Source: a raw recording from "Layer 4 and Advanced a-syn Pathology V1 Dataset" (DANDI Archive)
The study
Alpha-synuclein preformed fibrils, which seed Lewy-like aggregates, were injected into mouse primary visual cortex (V1), and neuronal calcium was imaged there in vivo months later. The files do not say whether this mouse received fibrils or was a control.

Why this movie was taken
It is one of many recordings collected to follow layer 4 activity 3-6 months after injection; this one is at 5 months. It was not chosen for what it shows and may be uneventful. Live Scnn1a-Cre:GCaMP8s mouse, two-photon imaging in V1. GCaMP8s, targeted mainly to layer 4 excitatory neurons, brightens when they fire; it does not label aggregates. The run is labelled DG, read as drifting gratings; stimulus times are not stored. Left: fluorescence, fixed contrast. Right: same field, dF/F against each pixel's 30th percentile in this clip, 0% (black) to +94% (white); fine speckle is noise and embossed edges are tissue motion. Excerpt: raw frames 40-639 of 1500, acquired at 10 Hz, four averaged per frame (0.4 s a frame), 0-59.6 s of clip time. Frames were rigidly aligned (largest shift 5 px) and smoothed; bleaching was not corrected. Scale not recorded; the picture may be rotated or mirrored.

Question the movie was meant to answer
During a visual stimulation run, which cells in this field change in calcium signal, if any, when, and are changes shared or independent between cells?

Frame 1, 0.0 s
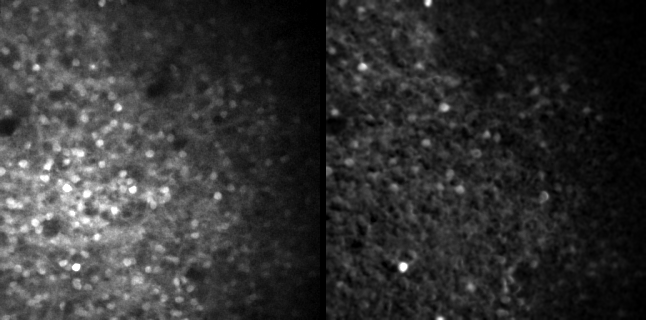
Layer 4 excitatory neurons of mouse V1 fill this field as small, densely packed somata within a glowing neuropil of dendrites and axons. These cells are known to receive visual drive from the thalamus, share it through recurrent excitation, pass it to layer 2/3, and be held sparse by local inhibition. Spikes admit calcium through voltage-gated channels, GCaMP8s binds it and brightens, so each soma reports its own recent firing. Drifting gratings should recruit cells by orientation, direction and receptive-field position. Alpha-synuclein is normally a presynaptic protein, so seeded aggregation could disturb this drive, but this mouse's treatment is unknown and aggregates are unlabelled.

At the start, firing appears sparse: a couple of dozen scattered neurons sit above their own baselines, a few strongly, while most neighbours stay near theirs. Many cells bright in raw fluorescence are not raised in dF/F, so their brightness probably reflects indicator level or steady calcium rather than a present transient. A few active cells appear as rings, consistent with GCaMP kept out of the nucleus. Dark gaps are probably blood vessels and unlabelled cells. The neuropil is slightly raised, which could be weak shared input or fluorescence not yet bleached. The dim flank gives too little signal to call its cells silent.

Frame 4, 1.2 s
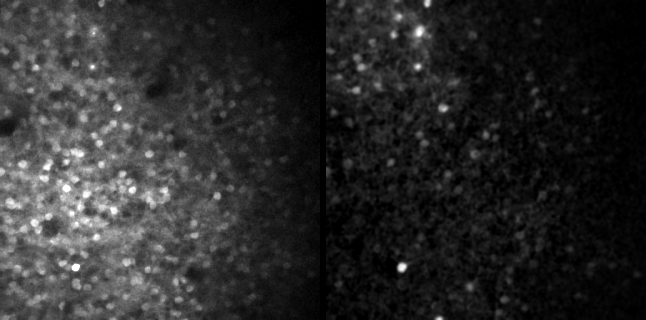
A local group of layer 4 neurons becomes active together while activity across the rest of the field wanes. Near the upper edge, one source brightens progressively from 0.4 s to 1.2 s. Several neighbouring somata and the surrounding neuropil rise with it, so the activity is shared locally rather than by the whole population. Common thalamic drive to cells with nearby receptive fields, amplified by recurrent excitation, could explain this, but without stimulus times a spontaneous event is equally possible. The strongest source looks like a point smaller than a soma in raw fluorescence, so it may be a dendrite cut in cross-section.

Elsewhere, the ring-shaped cell and several weakly active somata fade. The neuropil also falls within about a second, which makes bleaching an unlikely explanation for its earlier elevation; falling input or slight tissue movement fits better. The brightest lower neuron stays at the display ceiling, longer than a brief GCaMP8s transient should last, so it is probably still firing.

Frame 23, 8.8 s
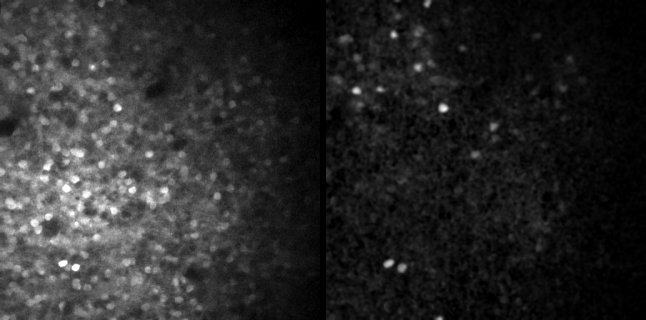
Layer 4 activity now has two time scales: a slow episode shared by about a dozen neurons, with individual firing schedules on top. Most of the shared group lies in the upper part of the field, where the neuropil is raised too. These cells build up together until about 5 s and weaken together from about 6 s, although each keeps its own strength. Common thalamic drive held up by local recurrent excitation could do this; so could a spontaneous change of state. The group's strongest source and its halo last to 5.6 s and then fade faster than the others.

Elsewhere cells follow their own courses. The lower neuron dims near 3.6 s, recovers by 4.4-4.8 s, then weakens again, which supports repeated bursts, since GCaMP8s normally decays within about a second. Its immediate neighbour stays quiet to 6.0 s, then climbs almost to the display ceiling by 6.8 s and overtakes it. A central cell peaks near 5.2 s and declines as a nearby upper neuron reaches its maximum by 6.4 s and stays high. The widespread texture at 6.4 s is tissue motion, not recruitment.

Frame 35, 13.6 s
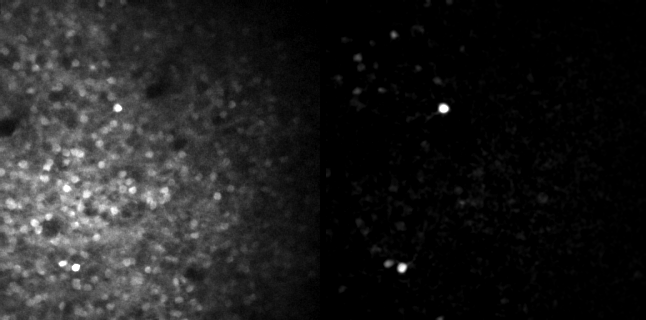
One layer 4 neuron deepens a firing episode that was already under way, while the shared upper group fades and then drops out. This soma, high since about 6 s, is near the display ceiling by 9.2 s and holds there through 13.6 s, too long for one brief GCaMP8s transient, so repeated spiking is likely. Thin processes leading from it emerge from 9.6 s and show best at 11.2 s. They are probably proximal dendrites, where back-propagating spikes would open calcium channels.

The lower pair overlaps but keeps separate schedules: the first-active cell takes the lead at 9.6 s and stays bright, while its partner strengthens until about 12 s, then fades. Two cells on the dimmer side decline by 11.2 s, and an upper one peaks near 10.4 s.

About ten cells stay raised until 12.8 s, but several lose signal together by 13.6 s, as neuropil falls by about a tenth across the field. Quiet somata keep the same sharp outlines through this step, so falling shared input fits better than a focal shift.

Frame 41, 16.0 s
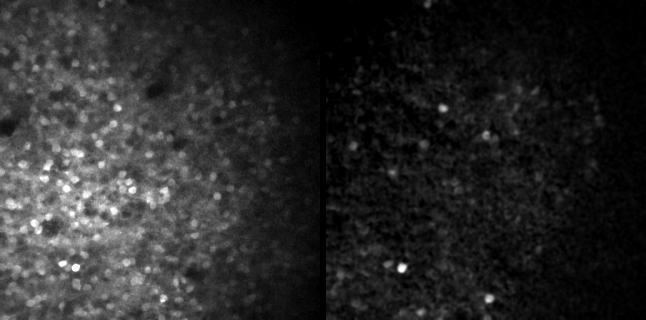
The active set of layer 4 neurons shrinks and changes members as patches of weak neuropil activity build. The strongly firing upper neuron stays at the display ceiling until about 14.8 s, then dims steadily through 16.0 s. Its spiking has probably slowed or stopped, leaving pumps and exchangers to clear its calcium while GCaMP8s releases what it bound. The small upper group also fades.

As they decline, a previously quiet neuron near the lower edge appears at 15.2 s and is strong by 15.6 s; several scattered somata in the middle of the field follow by 16.0 s. Neuropil rises too, first around the lower cells at 15.2 s, then more widely, with a separate patch toward the dimmer side at 16.0 s. Cell outlines do not change with it, and its patchiness is not what a movement of the whole plane would give. It therefore suggests local synaptic and dendritic activity, perhaps driven by a new grating or a spontaneous state change.

The lower pair's leader stays at the ceiling throughout, so it keeps firing independently of this turnover.

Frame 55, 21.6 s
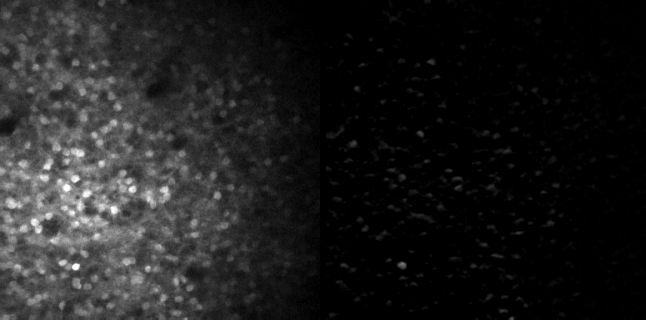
The strongest layer 4 neurons wind down, and only brief, scattered firing replaces them. The lower pair's leader leaves the display ceiling after 16.8 s and dims gradually to 21.6 s. This is slower than GCaMP8s decay, so its firing rate probably tapers, through adaptation, inhibition or waning drive. The lower-edge neuron instead drops from strong at 16.8 s to almost baseline by 18.0 s, suggesting a more abrupt stop, and makes a smaller second rise near 19.6 s.

Other cells take independent turns: one on the brighter flank is raised at 18.0-18.8 s and fades by 19.6 s, while a central neuron brightens sharply at 20.8 s and is already weak at 21.6 s, closer to a single short burst.

Neuropil falls by 18.0 s, returns by 19.6-20.8 s and falls by over a tenth at 21.6 s. Recovery excludes bleaching as the main cause. Embossed texture at 21.6 s shows a small sideways shift, but that cannot lower the mean signal of so wide an area, and the cell outlines stay equally sharp. These swings are therefore better read as changing neuropil activity.

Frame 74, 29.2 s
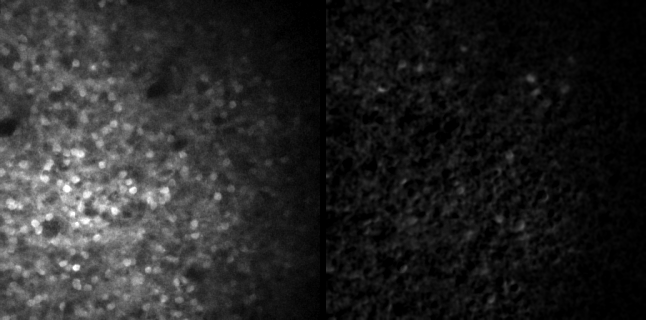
Layer 4 firing falls to a handful of neurons taking separate turns, then weak fluorescence spreads through the neuropil. The bright lower neuron is weak by 22.8-24.0 s, stands out again from 24.8 s and fades to near baseline by 29.2 s, suggesting a renewed burst rather than a simple continued taper. Meanwhile an upper neuron is raised at 24.0 s, dips at 25.6 s and strengthens through 28.0 s, while a central cell is clearly raised only near 24.0 s. On the dimmer flank, one cell peaks near 28.0 s and a close neighbour leads at 29.2 s, so those cells are not all silent; nearby receptive fields may give them common input.

Neuropil almost vanishes at 25.6 s, returns by 28.0 s and is broad by 29.2 s, when many somata remain dark holes within it. Cell outlines are as sharp at 29.2 s as before, so a focal shift is a poor explanation. The simpler reading is weak synaptic and dendritic activity around somata that are not spiking. In layer 2/3 of mouse V1, neuropil signals are known to be shared over far wider distances than somatic firing (PMC5519560).

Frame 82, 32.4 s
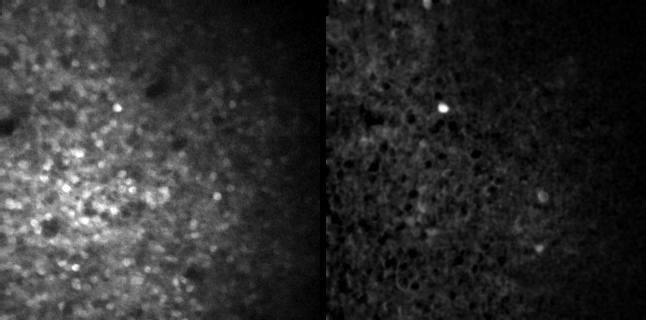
After a near-silent spell, one layer 4 neuron fires strongly again, and a few others join at different strengths. At 30.4-30.8 s almost every soma sits near baseline, and the pair active on the dimmer flank at 29.2 s fades out. The strong cell is the same upper neuron that held the display ceiling from about 9 to 15 s: it is only faint at 31.2 s, returns to the ceiling by 32.0 s and stays there at 32.4 s. Its close neighbours do not follow, so this is probably a burst driven by its own tuned input, with inhibition holding the others back. On the dimmer flank, one ring-shaped cell strengthens gradually from 31.2 s, while another is clear by 32.0 s and slightly weaker at 32.4 s: their onsets overlap, so shared drive is possible but unproven.

Neuropil jumps by over a tenth across the field at 31.2 s, before most somata respond, and stays high. Outlines are still sharp at that step and only soften slightly from 31.6 s, so the rise is real diffuse calcium signal rather than focus. The dark holes are somata that stay quiet within it. A change in arousal or movement could raise input widely and also shake the tissue.

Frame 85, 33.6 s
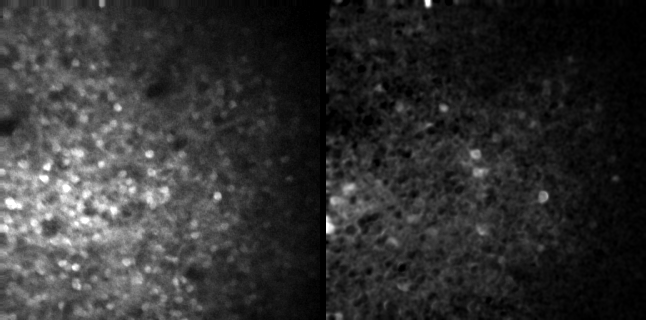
Several layer 4 neurons switch on nearly together as the previous burst ends. The strongly firing upper neuron holds at the display ceiling through 32.8 s, drops at 33.2 s and is weak by 33.6 s, a decline compatible with spiking stopping and GCaMP8s releasing calcium. At 33.6 s a cluster on the brighter flank and a close pair in the middle of the field rise within a single 0.4 s step, with a few weaker somata between and below them. Neuropil glows around the flank cluster, as local synaptic input or the active cells' own processes would produce.

This is more synchronous than most earlier turns, so a shared trigger is likely: perhaps a grating reaching cells with matching tuning, or a spontaneous event. Tissue motion at 32.8-33.2 s could sharpen the apparent onset, but it would not readily brighten these few somata and spare most neighbours. On the dimmer flank, the ring-shaped cell strengthens while its lower companion fades, so their overlap did not last.

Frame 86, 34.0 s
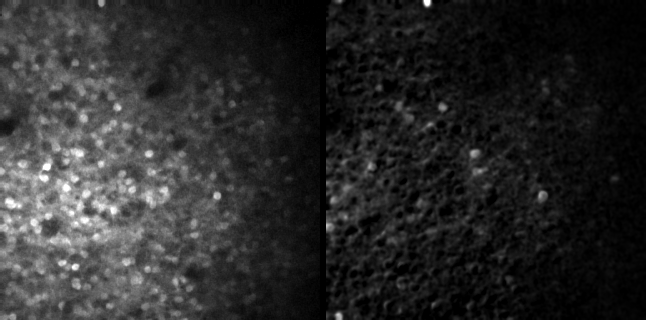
The shared episode breaks up within 0.4 s: the cluster of layer 4 neurons on the brighter flank fades sharply along with its surrounding neuropil, and most of the weaker somata below the central pair lose their signal. The close central pair outlasts them, its upper cell staying strong while the lower one dims. A drop this fast is compatible with a brief burst followed by GCaMP8s releasing calcium, and the pair's persistence suggests that cells with a near-common onset differ in how long they keep firing. One neuron just above the flank cluster newly stands out, and the ring-shaped cell on the dimmer flank stays bright.

Embossed texture covers the field, so the tissue has shifted slightly sideways. The same cell outlines remain recognisable, and they are a little sharper than at 33.6 s, so a section at another depth is not a good explanation for this selective fading. A shared trigger at 33.6 s, such as a grating onset or a spontaneous event, therefore remains the better reading.

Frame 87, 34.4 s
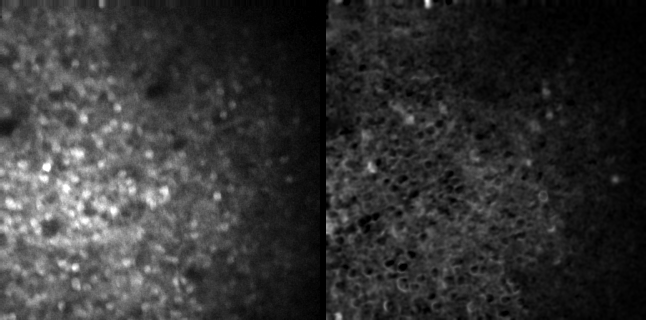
Diffuse neuropil activity rises again while the central pair of layer 4 neurons appears to fade. The mean signal climbs by several percent in 0.4 s, most strongly across the lower and dimmer half of the field. This frame is also smeared by motion: raw outlines blur as quiet somata become dark holes. Smearing spreads light but cannot add it, and the same cells are still recognisable in place, so synaptic or dendritic calcium is the likelier source of the rise; a small change of depth can only be a minor part.

The blur does affect how single cells read. The pair's upper cell drops from strong to a faint partial outline, its partner blends into the glow, and the ring-shaped cell on the dimmer flank thins to a rim. Some of that loss is the smear, so their fading firing is only probable here.

Some cells run against it: the neuron above the former flank cluster stays bright, and several small somata on the dimmer flank become clearer. Blur would weaken such small sources, so these are probably continued firing and new onsets.

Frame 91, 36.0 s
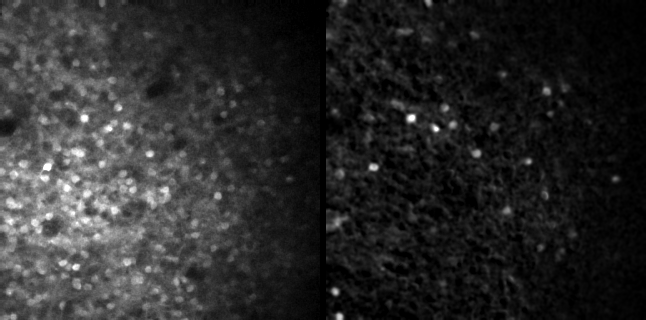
A second shared onset comes at 34.8 s, when several scattered layer 4 neurons step up within one 0.4 s sample, and a more staggered set follows. Near the lower edge cells turn on strongly and weaken by 36.0 s; other small somata on the dimmer side are lit only briefly. Such a brief common rise suggests a shared trigger, sensory or spontaneous. A central neuron goes from a faint ring at 34.8 s to a bright soma at 35.2-35.6 s, then dims, while a neighbour in the upper middle group strengthens sharply at 35.6 s and is near the display ceiling by 36.0 s. Another in that group is already raised at 35.2 s. Nearby cells may share a drive, such as a grating moving through their receptive fields, but each follows its own time course.

Neuropil is highest near 34.8 s, in a frame with fairly clear outlines, and declines gradually to 36.0 s. Its level does not track the blur, which is worst at 35.2 s, so the glow is mainly calcium signal rather than focus. The neuron above the former flank cluster dips in that blurred frame and returns by 35.6 s, so I cannot say whether its firing paused.

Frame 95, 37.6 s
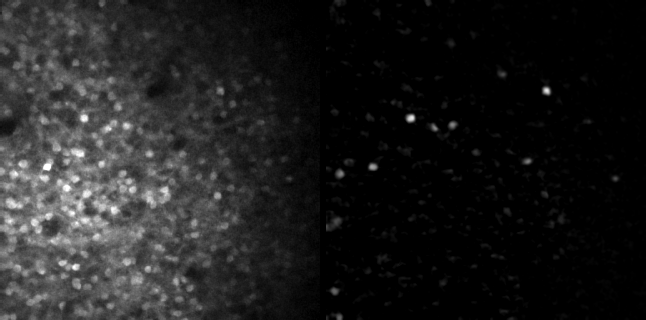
A small set of layer 4 neurons keeps firing while the others and the surrounding neuropil quieten. In the upper middle group, one soma stays near the display ceiling throughout, its close neighbour fades steadily after 36.4 s, and a third holds a moderate signal. A cell held high for over a second is probably still spiking, whereas its fading neighbour is clearing calcium. The central neuron and the cells at the lower edge also wind down.

Meanwhile, a cell on the dimmer flank strengthens from 36.0 to 36.8 s and stays prominent, and another near the brighter edge rises by 36.4 s. These opposite courses argue against one drive shared by the whole set and fit separate tuning or input.

A weak neuropil haze lingers to 36.8 s and nearly vanishes by 37.6 s, a fall of about a tenth. Most active somata dim slightly at that last step too. Cell outlines stay equally sharp, so a real drop in synaptic activity and shared drive fits better than a focal shift.

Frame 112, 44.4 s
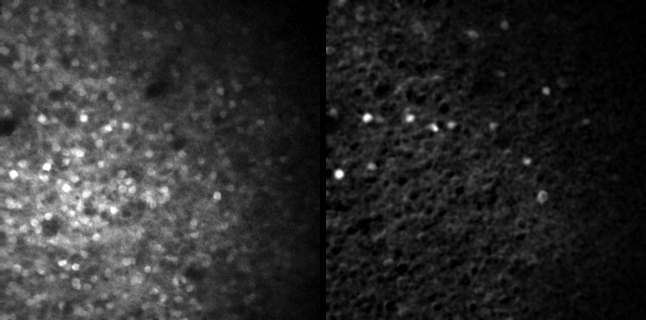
The same small set of layer 4 neurons stays active for almost seven seconds, each modulating its own level, instead of handing over to new cells. In the upper middle group, the leading soma dips by 38.8 s and recovers. The neighbour that had faded strengthens at 40.0 s and again at 43.2 s, while the third peaks near 42.0 s and weakens. Renewed spiking fits these rebounds better than leftover calcium.

Toward the brighter edge, one neuron climbs slowly from faint at 38.8 s to near the ceiling by 43.2 s, and another re-intensifies to match it as a nearby cell declines. Sustained input plus recurrent excitation could hold this set up, with separate tuning setting each course; disease cannot be inferred.

Neuropil is low for most of this time, so these somata fire without much diffuse activity around them. At 44.4 s it jumps by about a tenth across the field within 0.4 s, leaving quiet somata as dark holes. Outlines are as sharp as just before, so this is probably a wide rise in synaptic or dendritic calcium. The ring-shaped cell on the dimmer flank comes up with it and may be firing.

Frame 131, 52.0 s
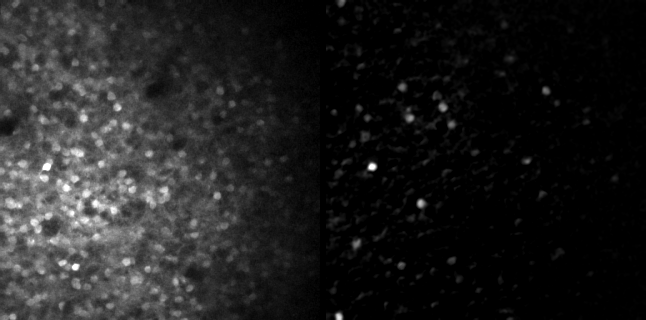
About ten scattered layer 4 neurons step up within one 0.4 s sample at 45.6 s, the clearest shared onset so far, as the set that had been holding together begins to break up. Quiet somata do not rise with them and outlines stay sharp, so this is firing rather than movement. A band of neuropil through the middle brightens too, as common input would produce, whether a grating or a state change. The edge cell that had reached the ceiling is already waning, while one upper middle soma strengthens and then fades. Another stays near the ceiling through 46.8 s and declines slowly, as spiking probably tapers.

Two cells from this onset, one toward the brighter flank and one below it, weaken at 46.8 s, are dim by 48.0 s, then recover together from 49.2 s and are still high at 52.0 s. Their repeated overlap suggests common tuned or state-dependent input, though two episodes cannot establish coupling. A lower-edge neuron is very bright at 50.8 s, and the upper neuron that fired through 15 s and again at 32 s returns near 51.2 s.

Neuropil falls by almost a tenth from 51.6 to 52.0 s without any change in sharpness, so declining synaptic activity explains it better than refocusing.

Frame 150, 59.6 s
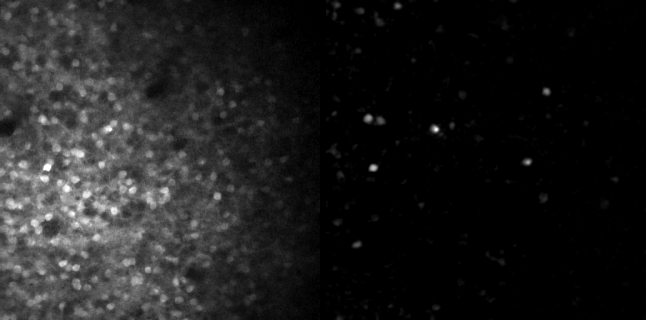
The active layer 4 neurons pause and return together twice, while each cell's share of the activity changes. From 53.2 to 54.4 s most active somata dim along with the neuropil; several then rise together at 55.2-55.6 s, and most dim again from 57.2 to 58.4 s. Quiet somata hardly change through these dips and stay sharp, so a focal or detection change is a poor explanation. Shared drive that weakens and returns fits better, perhaps through gratings ending and starting, or through brain state.

Within this common rhythm the pair from the last episode parts ways. Both are strong at 53.2 s, but by 56.0 s the lower one has weakened while its partner stays near the ceiling, so common drive is soon modified by tuning or adaptation.

Several upper middle somata also fade. A soma between them, not evident at 54.4 s, is bright by 56.0 s and among the strongest at 59.6 s. A flank neuron strengthens at 56.0-57.2 s, then declines as its immediate neighbour becomes clearer. On the dimmer side, one cell stays active while another peaks near 56.0 s.

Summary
Layer 4 excitatory neurons combine thalamic input with recurrent excitation, while inhibition is known to keep firing sparse. Spikes admit calcium, which GCaMP8s reports. Here few cells were active at once, but the number and membership changed in clear epochs.

From 0 to about 13 s some eleven neurons at a time were raised, many of them in one upper region, and they built up and faded together. A lower neuron and its neighbour kept their own staggered episodes until about 21 s, and one upper neuron stayed near the display ceiling until about 15 s. From about 14 to 31 s only about three cells were active at a time. Neuropil then jumped at 31.2 s, the same upper neuron burst at 31.6-32.8 s, and groups of cells stepped up together at 33.6 and 34.8 s.

From then on about a dozen cells at a time were active, mostly different ones from the early set. A further group rose together at 45.6 s, and the active cells dimmed and recovered together near 54.4 and 58.4 s. Seconds-long signals probably reflect repeated spiking. Neuropil swung by a tenth or more, often within 0.4 s, while cell outlines stayed in place and mostly sharp, so these swings are mainly real diffuse calcium signal. Vessel interiors follow them, so part of that light comes from tissue outside the imaged plane.

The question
The movie answers this largely, apart from the stimulus. Scattered individual neurons clearly change while most neighbours stay near baseline: the lower neuron at 0 and 16.0 s, upper middle cells at 36.0 s, and several separated cells at 59.6 s.

Changes are partly shared and partly independent. Slow rises and falls are shared by groups of cells more than chance alignment would give, and the best fast shared events are the onset at 45.6 s and the dips at 54.4 and 58.4 s, which quiet cells do not follow. The onsets at 33.6 and 34.8 s are likely shared too, but came with more tissue motion. Within these events neighbours start, stop and scale differently, as the lower pair and the pair from 49.2 s show.

Without stimulus times, I cannot assign any response to gratings. Nothing here indicates treatment or pathology.

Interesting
1. The population moved from one active subset, through a lull, to a largely different one; only a few of the strongest cells took part in both. Cell outlines stayed nearly the same throughout, so I am fairly sure this was not a change of plane. A different stimulus, arousal or locomotion could cause it, and the neuropil jump at 31.2 s came before most somata joined. Test with stimulus times, pupil and running records, and the remaining frames.

2. Some neurons stay high for several seconds, and the upper neuron returned at 32 s and near 51 s. This could be prolonged drive, recurrent support or altered excitability. Sustained signal is fairly certain; its mechanism is not. Test with simultaneous cell-attached recording, repeated gratings and comparison of fibril-injected with control mice.

3. Thin processes leave that upper neuron while it is bright at 9.6-14 s, probably dendrites invaded by back-propagating spikes. Confidence is moderate, since neighbouring neurites could contribute. Test with sparse labelling, fast volumetric imaging and soma-dendrite timing.

